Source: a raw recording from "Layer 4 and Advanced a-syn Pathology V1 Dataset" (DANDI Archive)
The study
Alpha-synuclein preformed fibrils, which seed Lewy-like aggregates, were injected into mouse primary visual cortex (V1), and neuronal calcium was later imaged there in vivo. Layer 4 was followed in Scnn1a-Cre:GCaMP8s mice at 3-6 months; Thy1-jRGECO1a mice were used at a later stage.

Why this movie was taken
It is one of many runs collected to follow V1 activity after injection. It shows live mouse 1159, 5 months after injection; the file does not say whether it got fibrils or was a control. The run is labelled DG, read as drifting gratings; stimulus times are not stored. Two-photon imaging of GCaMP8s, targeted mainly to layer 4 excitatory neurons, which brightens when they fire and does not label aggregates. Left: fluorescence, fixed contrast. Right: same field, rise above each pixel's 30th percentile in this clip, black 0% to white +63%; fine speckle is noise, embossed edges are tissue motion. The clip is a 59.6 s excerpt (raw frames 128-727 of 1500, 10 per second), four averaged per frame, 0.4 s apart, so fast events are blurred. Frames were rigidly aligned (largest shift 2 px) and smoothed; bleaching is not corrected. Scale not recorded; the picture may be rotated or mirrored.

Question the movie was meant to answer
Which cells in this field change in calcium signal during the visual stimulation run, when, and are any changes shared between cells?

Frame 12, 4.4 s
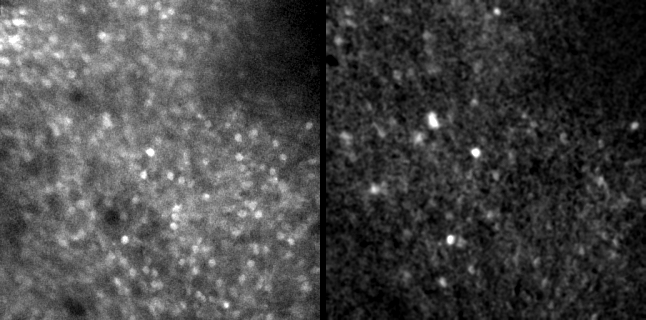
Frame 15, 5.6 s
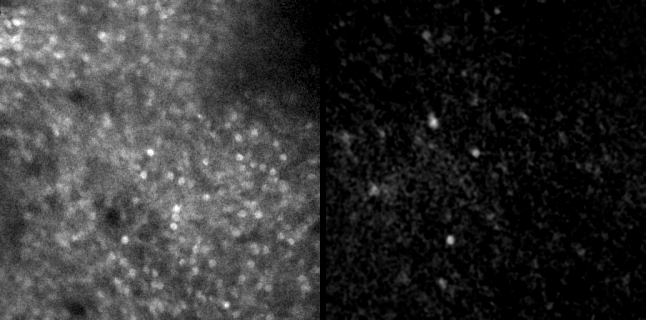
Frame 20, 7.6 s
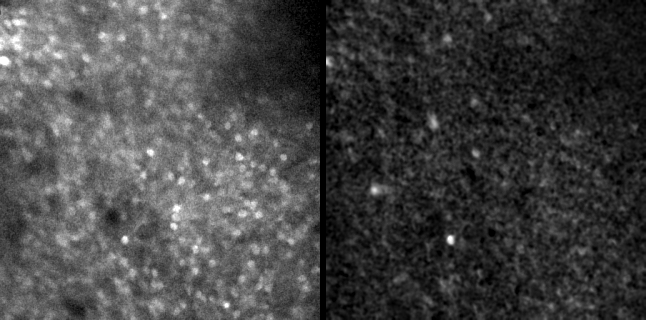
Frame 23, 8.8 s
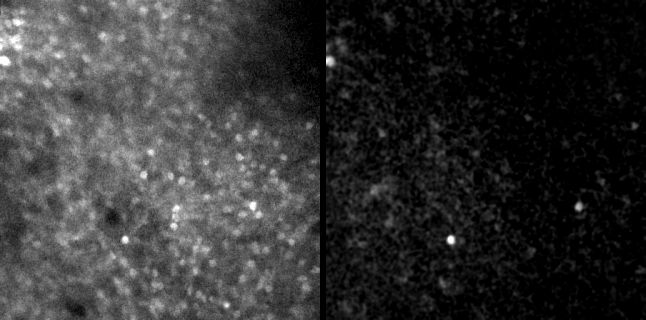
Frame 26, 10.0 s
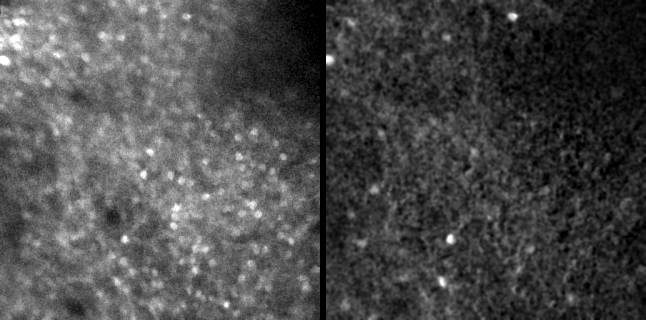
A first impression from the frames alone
Neuropil swells peak before the locked cell's flashes, by 0.4-0.8 s. The neuropil peaks near 4.0, 8.0, 12.0, 15.6, 31.6 and 35.6 s, while the right-edge cell is clearest near 4.4, 8.4, 12.4, 16.4, 32.4 and 36.0 s. Other somata also stand out as the neuropil collapses (4.4 and 36.4 s). A consistent offset this long exceeds synaptic delay, so the swell and the spikes may belong to different parts of the cycle. Inferred options are axonal input or arousal preceding selective firing, or screen light in one phase and a grating response in the next. The offset is only one or two averaged frames, and a falling background makes somata easier to see.

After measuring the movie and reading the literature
One neuron peaks just after the field-wide glow
In one recording from a mouse's visual cortex, one neuron brightens most about 0.4 s after the background glow of the tissue in 11 of 14 repeats of a 4-second cycle, but other neurons tied to the same cycle come early as often as late, so a general "glow first, cells later" rule is not shown.

Tests that could not be run come first: the raw 10 Hz recording, stimulus times and a laser-off recording are not available. The cause of the delay is therefore untested.

Seen: the field brightens every 4 s, its strongest rhythm. 43 of 331 somata lock to this period against 0-1 in neighbouring bins, and 0 of 307 do in the same mouse's spontaneous run. It is probably the trial cycle. Two of the five grating movies show no clear excess of locked cells, so that link is firm only in three.

The right-edge cell peaks after the neuropil in 11 of 14 cycles, with a median of 0.40 s, and its half-rise follows in 12 of 14, with a median of 0.26 s. The bootstrapped phase lag excludes zero in raw and subtracted data. It is not a visibility effect of a falling background, nor scan timing. Frame averaging coarsens the delay but treats both signals alike, so it should not create it; contrast display and the clip's excerpting do not enter. The six cited cycles are among the tidiest.

Does this mean the cell fires in a later part of the cycle? Partly. On raw data, slow decay without delay fits as well as decay plus delay. After ordinary ring subtraction a 0.3 s delay fits better, and deconvolving both signals leaves 0.34-0.38 s (0.13-0.16 s raw). A modest true delay is therefore likely, but its size depends on a contamination coefficient that cannot be fixed here.

It is not a general rule. Locked somata in this movie divide into 14 late and 14 early, and one strong cell leads the neuropil even in raw data. In 5 of 5 other movies neuropil is highest at the half-rise of large somatic events. In this movie that test is undecided: 21-26 events, with zero lag in 91% of bootstraps at coefficient 0.5, 60% at 0.7 and 24% at 1.0. Low coefficients favour zero lag through leftover background and high ones work against it. My earlier claim of zero lag here is withdrawn.

The swell is mostly not screen light: it scales with local brightness and the deep corner receives 0.17 of the mean-field change. An additive part up to about 30% and focus shifts remain possible.

The nearest opened paper reports neuropil leading somata in striatum (PMC6338468). What remains new is one cell's phase in one movie, which differing response phases among V1 cells would ordinarily give (inference).

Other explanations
1. Purely calcium kinetics, no firing delay: about 20%. Fits raw data, fits worse after subtraction.
2. General neuropil-first sequence (axonal input or arousal): about 8%. Against: half-rise at zero lag in 5 of 5 other movies and early-phase cells here. For: in this movie, neuropil is highest one frame before event peaks at subtraction 0.5-1.0, and at coefficient 1.0 one to two frames before half-rise (76% of bootstraps before zero); in the spontaneous run it leads event peaks by one frame at 0.7-1.0. No pupil or running data.
3. Screen light leak as the main cause of the swell: about 5%. Swell scales with brightness (r=0.90); deepest corner gets 0.17 of the mean-field change. Against my reading: corner and vessel folds are as large in percent as tissue (3.8-4.8% vs 3.8%), so up to about 30% additive signal, or out-of-focus neuropil, is possible. Laser-off test not available.
4. Motion: lateral shift correlates 0.11 and 0.03 with the swell. Focus change untested; normalised sharpness falls with the swell (r=-0.80), as added background would also give.
5. Visibility bias: cannot explain this cell, late also in raw data.

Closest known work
Nearest: PMC6338468 (passages opened): striatal cholinergic interneurons, GCaMP6s microendoscopy; neuropil rises up to 2 s before somatic events and decays faster (2.32 vs 4.35 s). Same: neuropil first, faster neuropil decay. Differs: region, method, spontaneous, a population effect. Left as new: only one cell's phase in a 4 s cycle in V1 layer 4.
PMC5519560 (passages opened): V1 L2/3 gratings; neuropil more reliable than cells; heavy neuropil correction delays response peaks. No lead in the passages read.
PMC10060165 (passages opened): jGCaMP8s has fast rise and slow decay.
PMC8643497 (abstract opening only): synucleinopathy cortical imaging; no timing seen.

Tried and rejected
Regressing out the ring forces a lag by construction. Full ring subtraction gave many antiphase cells (median -1.41 s), which become fewer at lower coefficients. Raw population lag of zero is contaminated by shared background. Deconvolving only the soma understated the delay; deconvolving both corrected this. Event test at z>10 left only 2-3 events here.
Weak points on the 4 s rhythm: locked cells clearly exceed neighbouring bins in DG02, 996 and 1101 (43, 15, 40), not in 1302 (7, neighbours up to 12) or 1004 (3, neighbours up to 2).

